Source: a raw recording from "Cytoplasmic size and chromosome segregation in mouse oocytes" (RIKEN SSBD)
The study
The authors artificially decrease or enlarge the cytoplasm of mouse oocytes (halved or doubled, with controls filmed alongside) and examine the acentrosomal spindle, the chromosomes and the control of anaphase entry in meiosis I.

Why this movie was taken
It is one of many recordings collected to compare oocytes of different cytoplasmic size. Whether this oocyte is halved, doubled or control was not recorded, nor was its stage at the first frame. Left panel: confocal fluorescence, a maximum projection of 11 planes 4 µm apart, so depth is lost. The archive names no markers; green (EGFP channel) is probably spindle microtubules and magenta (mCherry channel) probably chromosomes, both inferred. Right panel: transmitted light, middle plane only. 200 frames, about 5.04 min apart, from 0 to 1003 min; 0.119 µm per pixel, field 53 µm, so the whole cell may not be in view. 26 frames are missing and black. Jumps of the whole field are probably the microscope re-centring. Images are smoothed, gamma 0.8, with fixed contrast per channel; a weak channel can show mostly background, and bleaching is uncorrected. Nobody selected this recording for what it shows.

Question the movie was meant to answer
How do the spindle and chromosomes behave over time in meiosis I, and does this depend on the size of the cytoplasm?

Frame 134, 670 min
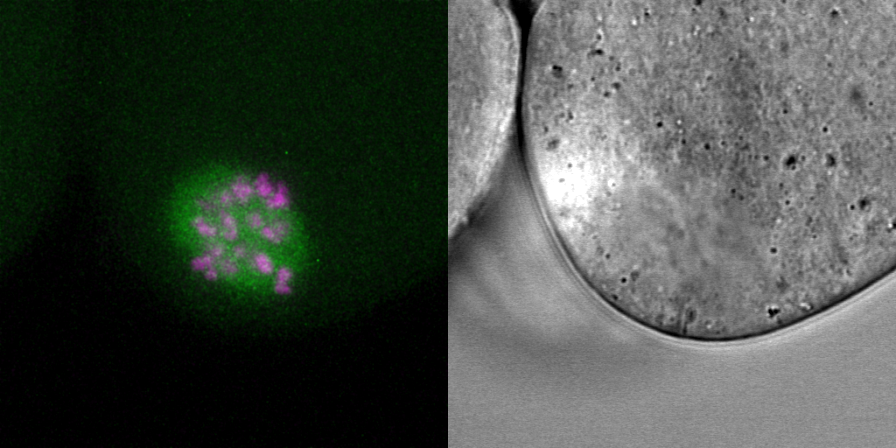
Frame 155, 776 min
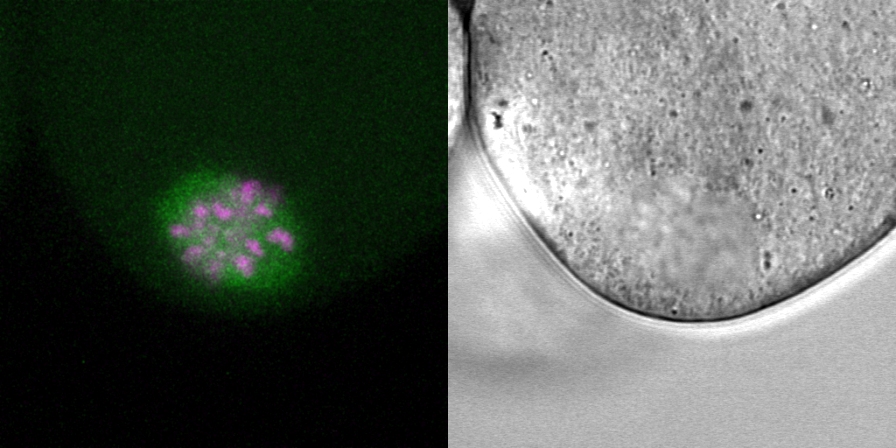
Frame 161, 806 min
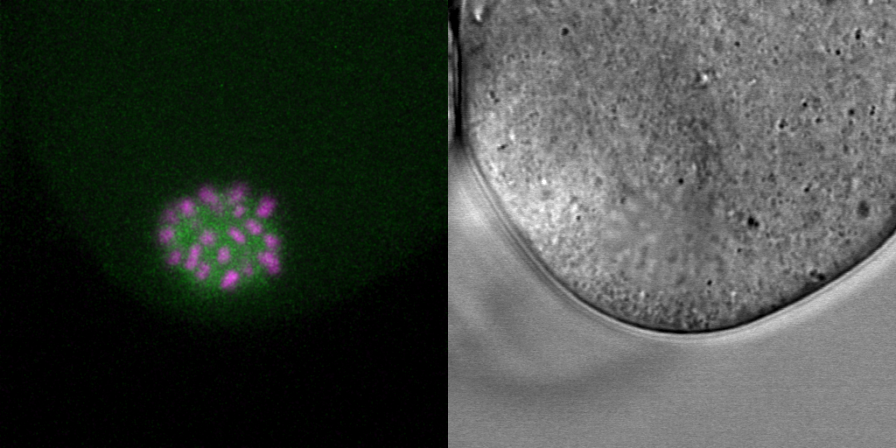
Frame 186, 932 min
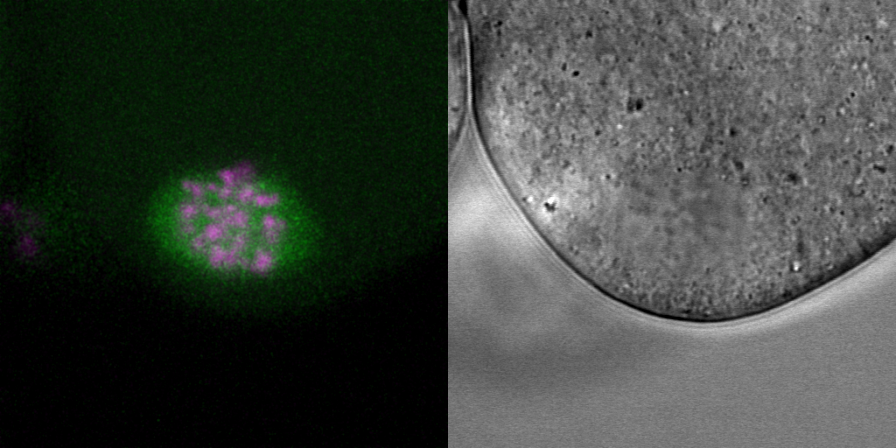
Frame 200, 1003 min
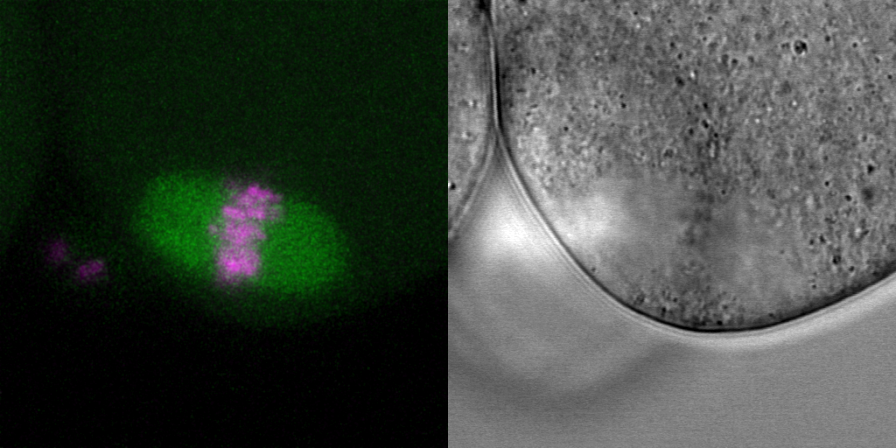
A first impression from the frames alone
The meiosis II spindle swivels by nearly a right angle while staying flat against the cortex. Seen: roughly 20 chromosomes lie in an end-on array until about 907 min. By 1003 min the same spindle is broadside, about 26 µm long with a plate 6 µm deep. It keeps its place a few micrometres from the cortex. Both views have the spindle axis roughly tangential to that nearest cortex, so the simplest geometry is a swivel about the cortical normal, not detachment or tipping inward. The blurred polar body lobe stays on the same side of the oocyte, which weakens whole-cell rotation, although polar body chromosomes do change in visibility. Established: actin holds the metaphase II spindle parallel to the cortex. Inference: cortical anchoring may fix distance and tilt yet leave the azimuth free, so the spindle turns like a compass needle. A swivel nearly an hour to two hours long in an arrested egg is not explained by the background.

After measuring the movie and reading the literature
Egg spindle slowly swivels beneath the cell surface
In 3 of 3 mouse eggs that could be followed after their first division, the spindle holding the chromosomes lay close under the cell surface and changed from an end-on to a side-on view over one to three hours at nearly constant depth; in the main movie the neighbouring polar body did not move as a rolling egg would require, but a partial roll cannot be excluded.

After the first polar body forms, a mouse egg waits at metaphase II with its spindle under the cortex. The first reader saw this spindle change from an end-on to a side-on view and proposed a swivel about the cortical normal.

The decisive test cannot be run: the original z planes are not deposited here, so neither the 3D axis nor an egg-fixed surface mark can be followed. What follows rests on projections.

The change of view is real. The outline goes from 14.6 x 12.1 to 24.3 x 12.0 µm. At constant true length that is 65-70° in 65-75 min, somewhat less than the right angle first claimed. Chromosomes lie in the single transmitted plane in 11 of 15 end-on frames and 1 of 7 side-on frames, as expected of a plate seen face-on. The spindle centre stays about 10 µm from the cortex and ends tangent to it. The membrane there is close to vertical, so the end-on axis was near tangent too. Tipping inward is very unlikely.

Did the spindle turn in the cell, or did the cell roll? In the main movie, a rigid roll of this size should bring the polar body through focus; it never became sharp and its bright spot kept its sign and nearly its place. This limits roll to about 20-37°, or perhaps 48° because the polar body is clipped by the field edge. It may also slide. A partial roll therefore remains quite possible.

The same change at steady depth occurs in 3 of 3 oocytes whose MII spindle is in view, over about 70, 135 and 180 min. Evidence against this reading: the face-on test is weak in other3 (4 of 15 frames); the shared direction is unexplained and could reflect settling in the chamber; in other2 an outside speck drifts about 7 µm, and the spindle partly turns back at the end. Other2 also shows, earlier, a plate turning beside a sharp, almost stationary polar body: a spindle can turn without its cell, although that episode is early MII and not strictly tangential.

The supported reading is a mainly in-plane swivel. Mechanism is untested: no actin was imaged and nothing was perturbed.

The nearest work opened, PMC8448345, describes MII spindles held parallel, rotating perpendicular after activation, or travelling round the periphery under PLK1 inhibition. Azimuthal turning during arrest is what remains new, as far as ten searches of open papers and the source abstract can show.

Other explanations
1. Whole-oocyte roll, full or partial, as main cause: about 28%. For: same sense in 3 of 3; polar body chromosomes first appear around frame 174; polar body spot drifts about 4-5 µm. Against: no focus crossing and steady spot sign. In other2 a speck 9-10 µm outside the cell stays detectable through the swivel but drifts about 7 µm relative to the spindle, from (-5.4,20.1) to (0.6,24.9), and its contrast sign flips late; it may be loose debris, so it is weak evidence about the egg. Granule tracking could not decide.
2. Growth plus congression from a round prometaphase spindle: about 9%. For: length rises late in 3 of 3; the face-on test is weak in other3 (4 of 15). Against: already bipolar earlier in main (24x10 µm at frame 126), and the plate is in one focal plane in 11 of 15 frames. Some real elongation is not excluded.
3. Tipping inward or detachment: under 3%; depth and tangency are constant.
4. Drift, bleaching, focus or threshold artefact: under 1%; green peak is steady near 110 and width unchanged. Projection alone hides depth and makes rivals 1 and 2 hard to exclude, but cannot itself create a 14.6 to 24.3 µm change.

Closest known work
PMC8448345 (opened, passages), the nearest: mouse MII spindle is actively held near and parallel to the cortex; after activation it rotates perpendicular to it, and with a PLK1 inhibitor 10 of 35 spindles travel around the cell periphery while parallel. Same: cortex-parallel MII spindle that can move. Left as new: turning of the axis within the tangent plane during metaphase arrest.
PMC7253481 (opened, passages): same laboratory, 11 planes at 4 µm, EGFP-Map4 and H2B-mCherry; MII spindle reforms a bipolar shape rapidly. Retrieved passages do not describe MII azimuth.
PMC9820079 (opened, passages): human MII spindle to polar body angle increases with time; position, not axis azimuth.
PMC3353562 (not opened; abstract opening): spindle displacement in frozen-thawed human oocytes.
PMC6063951 (not opened; abstract opening): bivalents rotate in meiosis I; a different object.

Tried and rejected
Granule correlation to detect cell roll: uninformative, lag-one correlation 0.05-0.16 throughout. First polar body sharpness mask lacked a working positive control; redone with one. Dark-rim depth of the polar body, 21.5-28 µm throughout, is too insensitive to use because it may be measuring background. Tangent angle in other3 end-on frames is noisy, 14±26°, as the outline is almost round. other4 not testable. Last literature search refused, limit reached.

